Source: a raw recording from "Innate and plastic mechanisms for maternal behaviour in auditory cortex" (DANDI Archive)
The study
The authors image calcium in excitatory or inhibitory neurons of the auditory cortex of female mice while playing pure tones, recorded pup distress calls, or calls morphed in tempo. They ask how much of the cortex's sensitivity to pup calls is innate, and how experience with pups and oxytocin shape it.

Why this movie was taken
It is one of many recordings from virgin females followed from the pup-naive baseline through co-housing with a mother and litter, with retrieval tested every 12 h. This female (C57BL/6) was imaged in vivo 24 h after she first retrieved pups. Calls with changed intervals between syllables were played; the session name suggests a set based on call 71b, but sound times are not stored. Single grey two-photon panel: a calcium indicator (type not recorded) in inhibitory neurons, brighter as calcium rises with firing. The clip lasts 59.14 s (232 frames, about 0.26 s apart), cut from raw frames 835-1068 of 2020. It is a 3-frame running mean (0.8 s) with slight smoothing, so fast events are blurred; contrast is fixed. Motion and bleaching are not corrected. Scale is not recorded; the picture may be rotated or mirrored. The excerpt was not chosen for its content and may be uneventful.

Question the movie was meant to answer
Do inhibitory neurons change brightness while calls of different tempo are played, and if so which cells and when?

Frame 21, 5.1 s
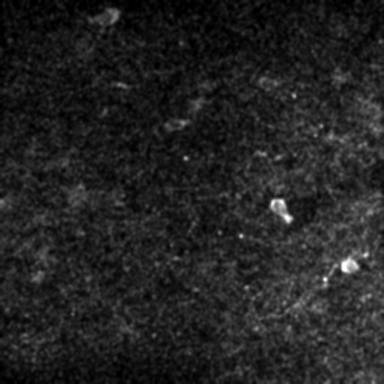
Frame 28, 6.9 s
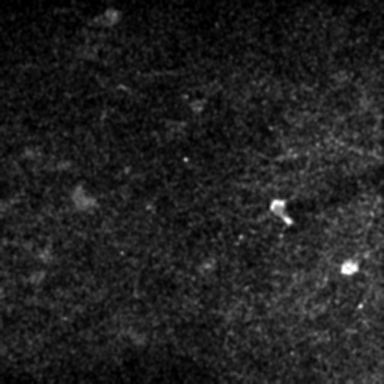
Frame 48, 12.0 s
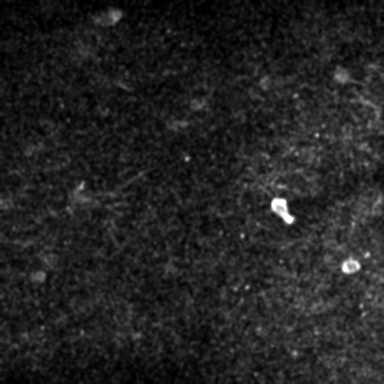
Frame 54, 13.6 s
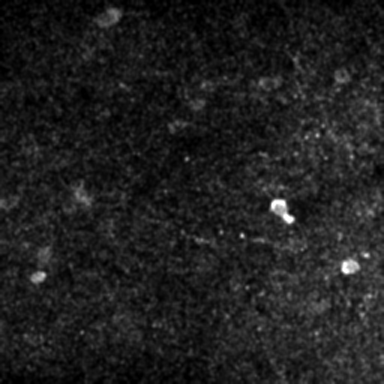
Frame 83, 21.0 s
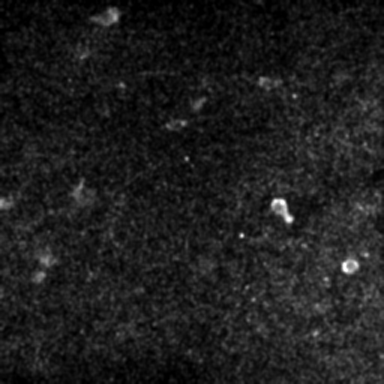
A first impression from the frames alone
Three widely separated interneurons brighten in sequence within about a second, and two rise again about 2.3 s later. Seen: the distant soma and the thick-process cell rise by 12.0 s and peak at about 12.3-12.8 s. The small soma is unchanged at 12.0 s, then nearly triples by 12.8 s. The thick-process cell and small soma peak again near 14.8 s, but the distant soma does not. Round or ringed outlines largely persist as brightness falls, which fits calcium clearance. Inference: a shared input, possibly a sound or an arousal change, recruited some interneurons and was repeated for a subset of them. The nearby punctum dims at 11.8-12.0 s, so refocusing contributes an unknown share.

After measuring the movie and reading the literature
Three inhibitory neurons brighten together once
In one of the two recordings of this spot in a mouse's auditory cortex, three widely spaced inhibitory neurons brightened within about half a second of each other, once, for a reason (sound, arousal or something else) that this file cannot reveal.

What could not be tested comes first. Sound times and behaviour are not stored, so neither a call nor arousal can be tied to this event. After structural changes are regressed out, no excess coactivity among automatically found cells remains in any of the six movies. No population-wide episode is therefore claimed.

What is seen is narrower: one coincident brightening of three inhibitory neurons out of eleven measured. The distant soma rises from about 226 to 802, the thick-process cell from about 920 to 1575, and the small soma from 356 to 1232. The thick cell clips the display, but its never-clipped pixels rise too.

Focus changes during the event: a punctum dims and processes appear beside the thick cell. Yet whenever that punctum dims elsewhere, the three cells stay at or below 255, 1149 and 711, and frames matched on three puncta are equally dark. Held-out prediction from surrounding structure leaves the three rises standing. That proxy predicts the punctum only moderately, and the distant soma falls as the plane settles, so part of its rise may be focus. Three weaker cells that seemed to join in are removed by the same correction.

The order is only half supported. Simultaneous onsets seen through a three-frame mean can appear up to 0.2 s apart, and scan timing shifts lags by up to 0.13 s in an unknown direction. The distant and thick cells thus cannot be ordered; the small soma is late by roughly 0.3-0.6 s. In the sister clip thick leads small once and follows it once, the second time by a lag too short to trust.

The paired second peak is not established. It is smaller than routine changes in these traces, and the dip before it coincides with a structural shift.

Is the coincidence more than chance? For any trio among eleven cells, circular shifts give p=0.0046 after correcting for selection. Against this, the pairs are otherwise uncorrelated or negative, the event is single, and the trio does not recur in the sister clip. A different trio coincides there. I put real calcium rises in all three cells at 0.75 and a shared drive at about 0.6, inferred only.

Shared fluctuation of interneurons is known from visual cortex (PMC5946730; PMC5030095), and axial-motion contamination is known too (PMC7318612). The source paper could not be opened. Nothing beyond this single instance is new. Unaveraged frames with sound times would settle cause and order.

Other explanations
1) Refocus alone. For: punctum dims, new processes by the thick cell. Against: matched frames stay low. About 0.1 for the whole event; about 0.3 that it materially enlarges the distant soma's rise; about 0.5 that it makes the dip between the 'two peaks'.
2) Real but independent rises coinciding. For: one event, pairs otherwise uncorrelated, no excess coactivity after structure regression. Against: selection-corrected p=0.0046 without that regression. About 0.25.
3) A fixed sequence. Against: in 838 thick leads small by about 0.6 s near 24.5 s and trails it by about 0.2 s near 30 s, the latter within the averaging limit; distant takes no part. About 0.05.
4) Call-evoked versus arousal- or movement-linked: undecidable; no preference.

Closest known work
Nearest: PMC5946730 (opened at passages): interneuron classes in mouse V1 are modulated jointly by locomotion and stimulus, and their populations show spontaneous correlations with pyramidal cells. Same: shared, partly spontaneous fluctuation; differs: V1, identified subtypes, running recorded. Left as new: only this one instance in auditory cortex of a co-housed virgin.
PMC5030095 (opened at passages): VIP and other interneurons in V1 correlate with running. Differs as above.
PMC7318612 (opened at passages): axial motion strongly alters apparent signals of boutons, somata relatively little. Same: punctum dimming; differs: boutons, z corrected.
PMC8387235 (opened at passages): auditory-cortex call responses during co-housing; no such event reported in the passages.
PMC6769006 (abstract only): inhibitory neurons of awake inferior colliculus; 'highly correlated with' something cut off in the listing.
PMC8058405 (abstract only): running and VIP cells in auditory cortex.

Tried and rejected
My draft claimed that grouped episodes in all five other movies support shared recruitment (uncorrected p 0.000-0.001; main 0.032). After structure regression none remain, so that claim is withdrawn. The draft also counted 6 of 11 cells; now 3. It said scan timing makes distant and thick simultaneous; the sign is unknown, so now 'cannot be ordered'. Unmixing the running mean gave no reliable sub-frame order. Thick-small lagged correlation peaks are low and broad (0.24 main, 0.21 in 838). Trio in 838: smallest z never above 1.3; a different trio (small soma, left-edge cell, cell at 268,83) coincides at frame 120, p=0.0004.
Could processing have made it? The 3-frame mean cannot create rises of this size or join distant events, but it can create lags up to 0.2 s and blurs onsets. Fixed contrast clips the thick cell and flattens its peak. Registration was mine and small. The clip covers 234 of 2020 raw frames, so rarity is unknown.

